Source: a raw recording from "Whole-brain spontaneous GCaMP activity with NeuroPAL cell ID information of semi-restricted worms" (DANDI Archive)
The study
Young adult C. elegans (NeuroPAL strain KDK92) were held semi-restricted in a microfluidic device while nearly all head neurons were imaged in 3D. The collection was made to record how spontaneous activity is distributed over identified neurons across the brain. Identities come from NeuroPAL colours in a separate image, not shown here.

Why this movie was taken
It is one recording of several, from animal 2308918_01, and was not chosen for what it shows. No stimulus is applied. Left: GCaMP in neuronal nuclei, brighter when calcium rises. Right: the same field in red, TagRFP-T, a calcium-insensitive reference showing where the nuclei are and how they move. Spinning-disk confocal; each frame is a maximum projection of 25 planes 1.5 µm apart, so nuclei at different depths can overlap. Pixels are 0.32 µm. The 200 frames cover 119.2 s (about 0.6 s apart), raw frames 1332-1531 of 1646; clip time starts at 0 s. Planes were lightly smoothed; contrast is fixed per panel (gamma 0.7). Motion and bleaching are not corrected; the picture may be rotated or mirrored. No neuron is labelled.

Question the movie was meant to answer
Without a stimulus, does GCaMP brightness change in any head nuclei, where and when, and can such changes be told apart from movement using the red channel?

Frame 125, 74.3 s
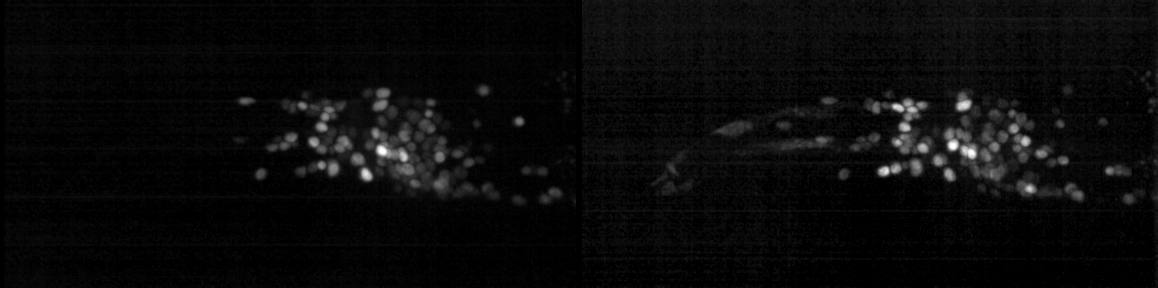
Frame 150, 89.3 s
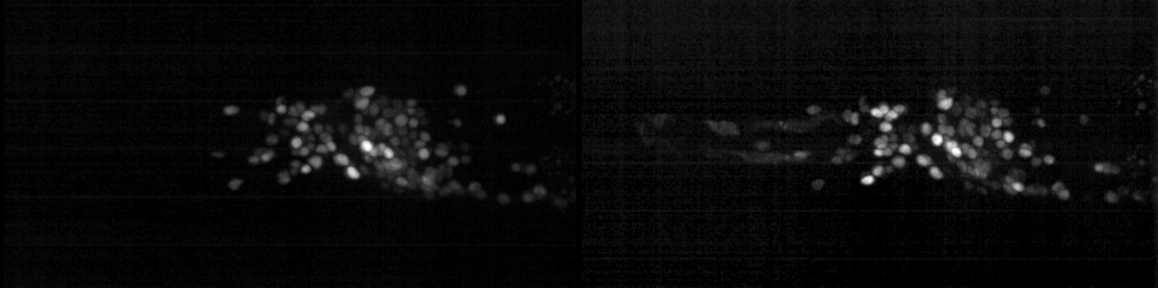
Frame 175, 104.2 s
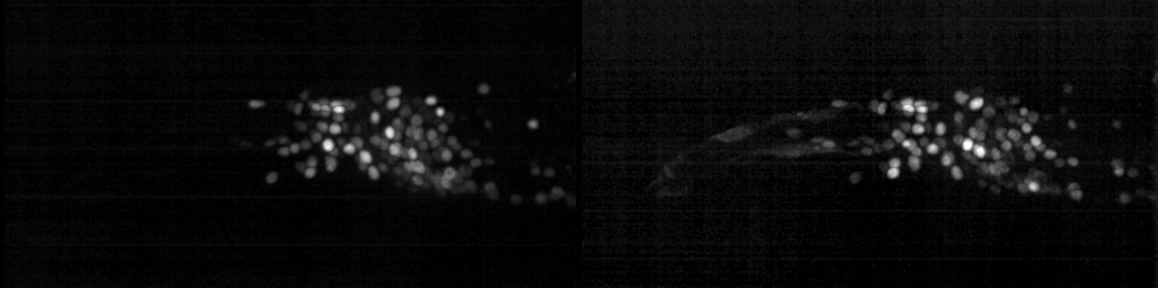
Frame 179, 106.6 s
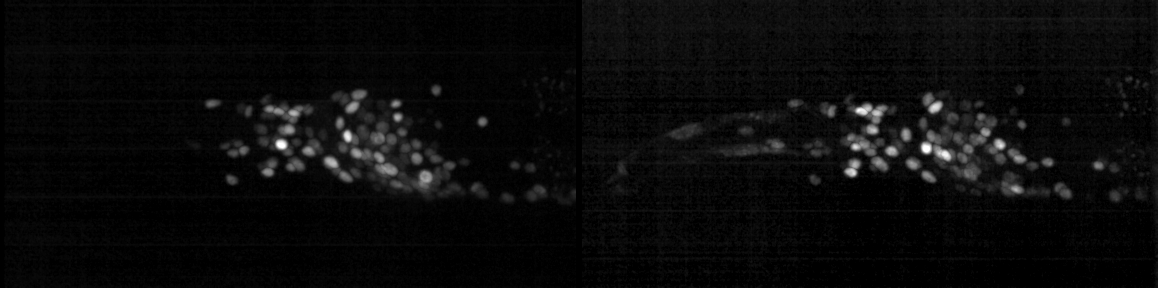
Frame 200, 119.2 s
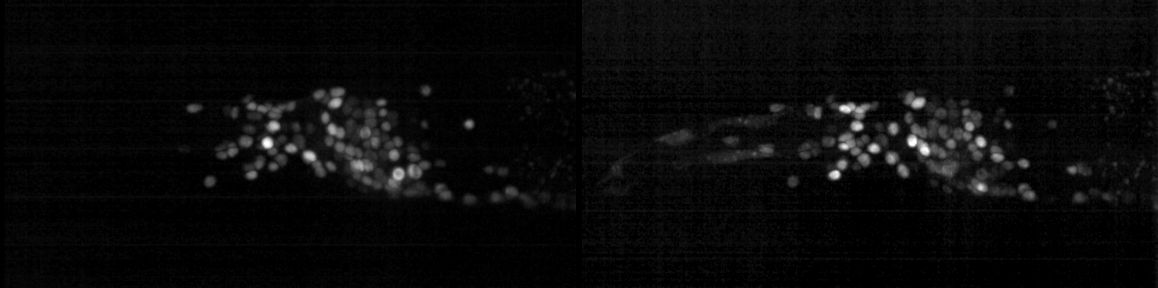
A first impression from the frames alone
Spontaneous, lasting redistribution of calcium across many head neurons with opposite signs. From about 97 s the ventral-edge nucleus and the central pair, bright in GCaMP for most of the clip, fall to a small fraction while their TagRFP-T stays strong. A ventral anterior nucleus, the neighbour of the ventral-edge nucleus and two rear ventral nuclei rise. The notes count 18 of 44 followed nuclei changing more than 1.5-fold, against 4 in most earlier comparisons and 12 in the worst. The pattern holds to the end through several head movements. Spontaneous whole-brain state switches are known in C. elegans, so the class of event is not new; which state this is, and why it comes in the fourth ventral bend and not the first three, is unexplained.

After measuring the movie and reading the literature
A resting worm's brain switches between activity patterns
With no stimulus, 17 of 54 followed head nerve cells in one worm changed calcium level within roughly ten seconds, 11 rising and 6 falling, which is most likely the already known switch between opposed command states of the worm brain, although no cell could be named.

What cannot be tested comes first. The clip has no neuron names, no measure of travel direction and only about 20 s after the change, so the cause and the identity of the state are inferred.

What is seen is firm. At about 97-109 s, 17 of 54 followed nuclei changed their GCaMP/TagRFP-T ratio more than 1.5-fold, 11 up and 6 down. Tracking again from a post-event reference gave the same 17, and none changed 1.5-fold in red. The sliding count peaked at 19 against a clip median of 2. A bright central nucleus fell to a third, the ventral-edge nucleus to about 0.4; anterior and rear ventral nuclei rose two- to three-fold, as the eye also sees. The pictures are maximum projections, so overlap adds error: red fell to 0.8 at two fallers and rose to 1.3 at one riser. That is too little to make the event.

Not all 17 belong to it. The nose bent ventrally from about 23, 44, 69 and 93 s, and five of the nuclei had also moved at earlier bends. Twelve of 54, eight up and four down, are specific to the event. Two of these twelve showed about 0.3 of their change at the third bend. That hints at near-misses, but ten did not, and one event cannot show a trigger. My first idea of two recruitment waves failed: onsets are continuous.

'Lasting' is limited to the end of the clip, and two risers were already falling. One companion central nucleus lost only half its signal.

Three of five other animals show a coordinated change by the same measure, one a weak change and one none. Nuclei were not matched across animals.

The likeliest explanation is a switch between opposed command states. The nearest paper opened, PMC13661047, describes bistable, anticorrelated AVA and RME clusters with faster SMDD and SMDV activity in restrained worms; PMC8570696 lists forward and reversal sets. Forward to reversal is slightly favoured by head swinging beforehand, but head position is ambiguous, and recurrence in this animal was not established. Sleep fits less well because more nuclei rise than fall, although movement did drop.

The record describes no such event and has no publication; searches found none. Nothing new is established. Three-dimensional traces with identities over all 1646 frames would decide the state and whether bends precede switches.

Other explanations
1. Depth change, overlap or swapped nuclei in the maximum projection. It cannot be excluded for each nucleus without 3D, but 0 of 54 changed 1.5-fold in red and a second tracking gave the same 17. Red fell to 0.80 at two fallers and rose to 1.31 at one ring-shaped riser, so those ratios carry projection error. About 3% as the main cause.

2. Bleaching, display or splicing. Opposite signs, frame means flat within about 10%, few saturated pixels, no repeated frames. Under 1%.

3. Only a ventral bend. Accounts for up to 5 of the 17; the other 12 did not follow earlier bends by 0.4 or more of their final change. About 5% for the whole event; the bend as a trigger is untested.

4. Microfluidic sleep. Described as a broad fall in activity with quiescence (PMC6834590). Against it, 11 nuclei rise and 6 fall; for it, cloud motion fell from 7-10 to about 4 px per frame, and part of that lies within one held bend. About 5%.

5. A reversal-turn sequence rather than one plain state. Not excluded; counted inside the main explanation.

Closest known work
PMC13661047 (opened, passages), nearest: same - NeuroPAL worms restrained in a chip, bistable anticorrelated AVA and RME clusters plus faster anticorrelated SMDD/SMDV; differs - bacterial or buffer stimuli, identities known. The captions of its Figure 1f-k suggest traces of this kind; figures not seen.

PMC8570696 (opened, passages): same - mutually exclusive forward and reversal brain states; differs - behaviour and RIM manipulation.

PMC8439659 (opened, passages): same - whole-brain activity in moving and immobilised worms with AVA transients; differs - crawling or paralysed animals, and it reports that immobilisation alters correlations.

PMC6834590 (opened, passages): same - spontaneous global switches in partly immobilised worms; differs - broad fall with quiescence.

Kato 2015 not opened. Left as new: nothing established, only another unlabelled example without a stimulus.

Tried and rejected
Two waves of recruitment, proposed in my first draft: withdrawn. Onsets spread continuously over 97-109 s, their order depends on threshold, and half-change times run from 96 to 109 s without a gap.

Same state at clip start: some risers begin high and decay, and the projection begins at 0.27, but pattern correlations are inconsistent.

Cloud position as a sign of direction: inconclusive.

Fixed-place trace of the bright ventral anterior nucleus (144,312) jumped between neighbours before the event; its number is not used, though it brightens by eye.

Red dropouts at 33-36 s, when the head retracted, were not interpreted.

